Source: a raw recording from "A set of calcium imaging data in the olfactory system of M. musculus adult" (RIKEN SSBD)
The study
The authors use in vivo two-photon GCaMP imaging to compare activity during nasal airflow and during odors, in sensory neurons of the nose, their axon terminals in olfactory bulb glomeruli, and mitral/tufted cells.

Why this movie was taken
It is one recording of many, in a series with airflow and odor trials (for example amyl acetate). Here the stimulus is increased nasal airflow (rates unknown), under artificial sniffing, one cycle per 0.6 s (inferred). The field is olfactory bulb glomeruli; the signal is inferred to come from mitral/tufted cell dendrites. GCaMP variant and genotype are not given. Both panels show the same 481 x 24 µm strip. Top: gray fluorescence. Bottom: dF/F against the mean of 36-41 s; black no change, red +30%, yellow +80%, white +150% or more, blue -25%, cyan -50%. There are 256 frames, 0.109 s apart, each the mean of 3 scans, covering 36.0 to 63.9 s of a 70 s recording. Stimulus times are not recorded; onset near 43 s is only inferred from sampled trials. No breathing trace, motion correction or bleaching correction. The dF/F is blurred (4 µm), so fine detail is lost. The recording was not chosen for its content and may be uneventful.

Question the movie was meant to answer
Does fluorescence in this strip change when nasal airflow is increased, and if so where, when and in which direction?

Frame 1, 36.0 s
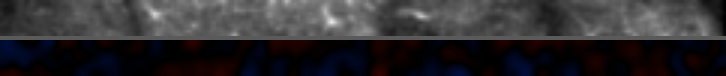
The strip crosses several olfactory bulb glomeruli, the round knots of neuropil where sensory axons from the nose contact mitral and tufted cell dendrites. From other work, each glomerulus collects axons of sensory neurons carrying one type of odorant receptor, and their glutamate excites the dendrites of its mitral/tufted cells, while periglomerular and short-axon cells inhibit both axon terminals and dendrites. GCaMP, here probably in those dendrites, brightens when calcium enters during depolarization and spiking. Many olfactory sensory neurons also respond to mechanical force, so stronger airflow could drive glomeruli without an added odor; it could also recruit inhibition and lower calcium in some of them. The experiment tests which happens, and in which glomeruli.

At this moment the circuit is in its baseline state, with artificial sniffing presumably already running. Broad stretches of moderately fluorescent neuropil are separated by darker gaps, probably glomerular borders or vessels, and a few brighter spots may be thick dendrites or juxtaglomerular cell bodies. Relative to the 36–41 s mean, calcium shows only weak, scattered rises and dips that do not follow whole glomeruli. This fits noise or small spontaneous fluctuations, and no glomerulus is yet clearly active or suppressed as a unit.

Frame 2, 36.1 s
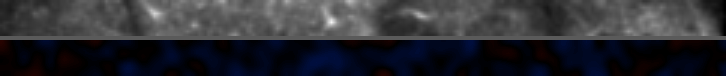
The glomeruli remain in their baseline state, with no distinct response in this tenth of a second. The dF/F signal slips slightly below its 36–41 s average across much of the middle of the strip and parts beyond it, where weak rises and dips were mixed a frame ago. The dip is faint, well short of a 25% loss, and it spans several presumed glomeruli and the gaps between them instead of filling one and stopping at its border. Inhibition confined to a single glomerulus would be expected to respect that border.

A shared cause is more likely: a slight shift of the tissue in depth, frame-to-frame noise, or possibly the low point of a sniff-locked calcium rhythm common to many mitral/tufted dendrites. If it is the rhythm, the dip should return about every 0.6 s; a single step cannot show that.

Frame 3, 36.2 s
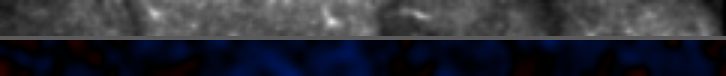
The glomeruli are still at rest, and the shallow dip of the last frame continues, slightly deeper in the middle of the strip, while small patches of weak rise persist elsewhere. Its lasting across two frames makes independent noise in each frame a less complete explanation, although the change is still no larger than the baseline flicker. If it is biological, the mitral/tufted dendrites are probably between bursts of input: calcium is being pumped out and GCaMP is releasing it, so fluorescence sags over a few tenths of a second without active inhibition being needed.

The dip still does not fill one glomerulus and stop at its edge, and the brighter dendrite-like or cell-body-like spots keep their places. That argues against a large sideways shift, but not against a small movement in depth. A rebound within the next few frames, then repeated dips, would favour a sniff rhythm.

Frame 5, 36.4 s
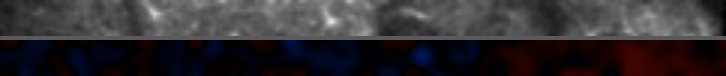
The last stretch of neuropil, beyond the final dark gap, has probably begun a small calcium rise of its own while the other glomeruli stay near baseline. Weak, patchy brightening appeared there about 0.1 s ago. It has now merged into a continuous rise, still below +30%, that is strongest in the brightest neuropil and weaker toward and across the gap. The mid-strip dip is fading at the same time, apart from a few small patches.

A rise within two frames fits a burst of sensory input depolarizing the mitral/tufted dendrites of one glomerulus, perhaps on one artificial sniff. Baseline airflow would be enough, since the increase is not expected until about 43 s. Because the two regions now diverge, a single cause shared by the whole strip, as I suggested earlier, explains less. A tilt of the tissue in depth could still brighten one end, and the weak spread across the gap leaves that open. Repeats every 0.6 s would favour sniff-driven input, although movement locked to breathing could share that rhythm.

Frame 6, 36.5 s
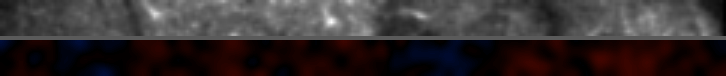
The mid-strip glomeruli have now swung from slightly below to slightly above their baseline calcium, one frame after the last stretch of neuropil rose. The rise is small, about +2 to +3% on average, but covers most of the middle, where the dip had been, while the last stretch stays raised by about 4%. The neuropil just past the mid-strip dark gap remains slightly low, and the opposite end of the strip is mixed. My reading of a rise belonging to the last glomerulus alone now looks too narrow.

The rebound comes about 0.3 s after the dip, roughly half a sniff cycle, so baseline sniffing may be delivering sensory input that depolarizes mitral/tufted dendrites at slightly different phases. From other work, glomeruli do differ in sniff timing. The mid-strip rise runs roughly from the first dark border to the mid-strip gap and stops there, as a glomerular response should, although the last stretch's rise still spreads across its own gap. One swing is not a rhythm, and a small breathing-locked movement in depth remains an alternative, but bright dendrite-like spots keep their places and the neuropil between the two rising regions does not follow them.

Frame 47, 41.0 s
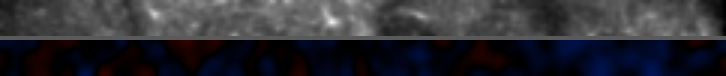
The glomeruli are still in their resting state, but over about seven more sniff cycles their calcium keeps a regular small rhythm. Mid-strip and the last stretch each swing by roughly 2% above and below baseline once every 0.6 s, the pace of the artificial sniff. The first stretch and the neuropil past the mid-strip gap show much less of it. Neither active region settles above or below its baseline, so there is no lasting inhibition and no sign of bleaching.

The last stretch leads mid-strip by about 0.1 s. In the latest cycle it peaks near 40.6 s and is falling as mid-strip peaks at 40.7 s, and it is already low again at 41.0 s. This supports the idea that ordinary sniffs drive different glomeruli at different phases; respiration-locked input to glomeruli without added odor is known from other work (PMC7378796). A rigid movement of the tissue would be expected to act on the whole strip together, so it explains this order and the borders less well, though a small movement component cannot be excluded. The swings are calcium entry into mitral/tufted dendrites at each sniff, probably driven by airflow-sensitive sensory axons. An airflow response must be larger or longer than these swings.

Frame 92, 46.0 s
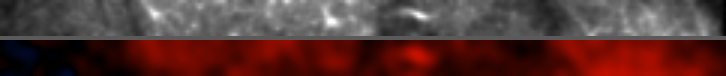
Most glomeruli in the strip have switched to a strong response, which began abruptly at about 43.6 s. Calcium in the last stretch rises first and mid-strip follows about 0.1 s later; within two or three frames both reach about +25%, and they peak near +27 to +28% during the first two sniffs. A bright process just past the mid-strip gap, probably a dendrite, rises at the same time but reaches its maximum, about +35%, on the second sniff. Neuropil around that process responds more weakly, and the first stretch rises by no more than about 2% up to its dark border, so the response is selective. Those sharp borders and steady landmarks make tissue movement a poor main explanation.

The onset fits increased airflow near the inferred 43 s, though the stimulus time is unrecorded. Stronger flow is probably exciting mechanically sensitive sensory axons, whose glutamate depolarizes mitral/tufted dendrites; in other work airflow alone drives about half of glomeruli, by amounts that differ between them (PMC13116878). More background odor reaching the nose is an alternative.

The response already declines: by about 46 s sniff peaks in mid-strip and the last stretch have fallen to roughly +16 to +20%, while the process has weakened little. Sensory adaptation or growing inhibition could cause this. Calcium still waxes and wanes on the raised floor, as if each sniff adds input before the last has cleared, and the last stretch keeps its lead of about 0.1 s.

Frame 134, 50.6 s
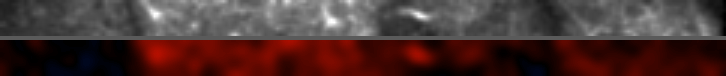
The same glomeruli are still active several sniffs later, so the response is sustained, but it has been shrinking. Since 46 s the sniff peaks in the last stretch have fallen from about +20% to +13%, those in mid-strip only from about +16% to +14%, and the calcium floor between sniffs has dropped to roughly +7% in both. Adaptation of sensory axons or growing inhibition by periglomerular cells would explain the gradual loss; a study of prolonged odor stimulation traced weaker glomerular responses mostly to the sensory neurons (PMC4585128), but nothing here tells the two apart.

The bright dendrite-like process followed a different course. It kept sniff peaks near +30% until about 49.8 s and then stepped down to about +21% in the latest cycle, so it does not simply copy its neighbours. The first stretch remains near baseline up to its dark border, so the response is still selective.

The last stretch is near its low point now. It peaked at 50.2–50.3 s, while mid-strip peaked around 50.4 s and is still high as the last stretch falls. The same lead of about 0.1 s holds across all the cycles since 46.0 s, which favours glomerulus-specific sniff phases over a shared movement.

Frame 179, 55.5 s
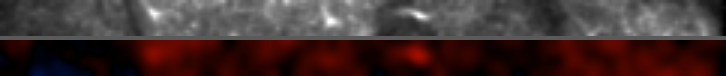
The same glomeruli remain active, and mid-strip and last-stretch responses have settled close to a plateau. Since 50.6 s, sniff peaks in both have stayed at about +12 to +15%, with calcium falling to about +6 to +8% between sniffs, so each sniff still adds calcium before the last has cleared. Mid-strip neuropil looks much dimmer than at 50.6 s mainly because this is a later sniff phase. The earlier decline of the last stretch was real but has levelled off; it is not a progressive loss of drive.

The last stretch leads again, strongest around 55.1 s, with mid-strip following near 55.3 s, and it does so throughout these cycles. This steady order favours different sniff timing in the two groups of mitral/tufted dendrites.

The dendrite-like process stays raised throughout but is weaker than before, mostly +13 to +25% and unevenly so. Its sniff swing is small relative to its floor, which could reflect steadier drive or slower calcium clearance. The first stretch stays within about 1% of baseline on average, so its shifting weak dips are best read as noise, not lateral inhibition.

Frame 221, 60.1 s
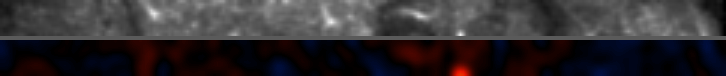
The airflow response has ended. Sniff peaks in mid-strip and the last stretch were still about +13 to +14% at 55.7–55.8 s, then dropped to about +7% on the next sniff and reached baseline by about 57 to 57.5 s. The dendrite-like process lagged, still near +10% at 57.5 s and flat by about 58 s, as if it clears calcium more slowly. After a plateau of several seconds, a loss of every response within two or three sniffs fits airflow returning to its lower rate better than adaptation, with mitral/tufted dendrites clearing calcium as sensory input falls, though the stimulus end is unrecorded.

Small sniff-paced swings continue at baseline. The last stretch now averages about 2% below its starting level, and the part of mid-strip nearest the gap about 3% below. This undershoot need not be inhibition left by the response: in a companion odor trial through the same strip, mid-strip sagged by about 4% at this time without having responded, so bleaching or a small depth shift is enough.

One small spot past the mid-strip gap, at the strip's edge, began brightening at about 57 s, after the response had faded, and climbed over about 2 s to above +30%. It might be a juxtaglomerular cell or process with slow, lasting calcium entry. Neighbouring landmarks have moved sideways by only about 0.5 µm and did not shift as the spot grew, so sideways drift does not explain it; movement in depth remains possible. The same small drift does account for much of the thin rise along the first dark border.

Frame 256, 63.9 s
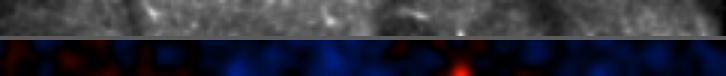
The responsive glomeruli remain back at rest, with only small sniff-paced calcium swings, so the loss of the raised floor has lasted several cycles. In this cycle the last stretch rises weakly at 63.5 s and falls by 63.7 s, while mid-strip starts low, rises weakly around 63.6–63.7 s and is low again by 63.9 s. Single swings are small, about 2% either way, but they repeat every 0.6 s and the last stretch leads by about 0.1 s, the order seen before and during the response. Baseline sniffs thus drive these mitral/tufted dendrites in the same sequence. Stronger airflow enlarged the swings less than twofold on the plateau and mainly added a sustained floor beneath them.

Mid-strip neuropil beside the gap stays mostly 3% low, and the last stretch about 2% low, which bleaching or a small depth shift could explain without residual inhibition. The bright edge spot holds its raised level without following the sniffs, so it is not driven by the rhythmic input of its neighbours. The landmarks around it stay in place, which leaves a lasting calcium rise in one cell or process, or a structure moving in depth, as the choices.

Overall, calcium rose selectively and reversibly in mid-strip, the process past the gap and the last stretch, with no clear suppression. Airflow is the likely cause, but this is one trial without recorded stimulus times.

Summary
Sensory axons excite mitral/tufted dendrites within olfactory bulb glomeruli, while local interneurons restrain both; GCaMP reports the resulting calcium. From 36.0 to about 43.5 s the circuit rested, but mid-strip and the last stretch swung by about 2% either way every 0.6 s, with the sniff, the last stretch about 0.1 s ahead. At about 43.6 s calcium jumped in mid-strip, the last stretch and the dendrite-like process past the mid-strip gap. Mid-strip and the last stretch peaked near +27 to +28% within the first two sniffs, and the process near +35%. The first stretch rose by no more than about 2%.

Mid-strip and the last stretch lost about half of this response by 50 s, then held a plateau with sniff peaks of +12 to +15%. The sniff swings rode on a raised floor, probably because each sniff added calcium before the last had cleared. The process stayed near +30% at its sniff peaks until about 49.8 s, then weakened. From about 55.9 s every response collapsed within two or three sniffs; mid-strip and the last stretch reached baseline by about 57.5 s and the process by about 58 s. Small sniff swings continued to 63.9 s. One spot at the strip's edge brightened from 57 to 59 s and stayed bright; sideways drift does not explain it.

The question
Yes: fluorescence changes, and it rises. Mid-strip, the process, the weaker neuropil around it and the last stretch increased selectively and reversibly from about 43.6 to 57–58 s, and the onset fits the inferred stimulus near 43 s. The first stretch did not clearly respond, and no region was convincingly suppressed: the 2–3% sag after the response is no larger than one in a companion amyl acetate trial of the same strip, where mid-strip had not responded. That trial evoked only a brief rise in the process, so the large response in mid-strip and the last stretch is not common to every trial. The movie answers where, when and in which direction. The cause stays partly open: stimulus times are unrecorded, this is one trial, and background odor carried by stronger flow is not excluded.

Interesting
1. The last stretch led mid-strip by 0.10–0.13 s before, during and after the response, and by the same amount at baseline in the odor trial. These glomeruli probably receive sniff-driven input at different latencies, and stronger airflow did not change their order. High confidence in the lag, moderate in its cause; image axon terminals against a recorded airflow trace, varying sniff rate.

2. Mid-strip and the last stretch declined mostly in the first few seconds, whereas the process held until about 50 s and cleared last. Sensory adaptation, growing inhibition or different dendritic calcium clearance could explain this. The difference is clear, its cause is not; record flow, image axon terminals and dendrites together, and block GABA receptors locally.

3. The first stretch stayed nearly silent up to its dark border while its neighbour responded, and it lacked a clear sniff rhythm even at rest. Its receptor type may be less sensitive to force, or inhibition may cancel its input; its dim fluorescence also allows weak indicator expression. Low confidence in the cause; step odor-filtered airflow upward, test odors there, and image its axon terminals.

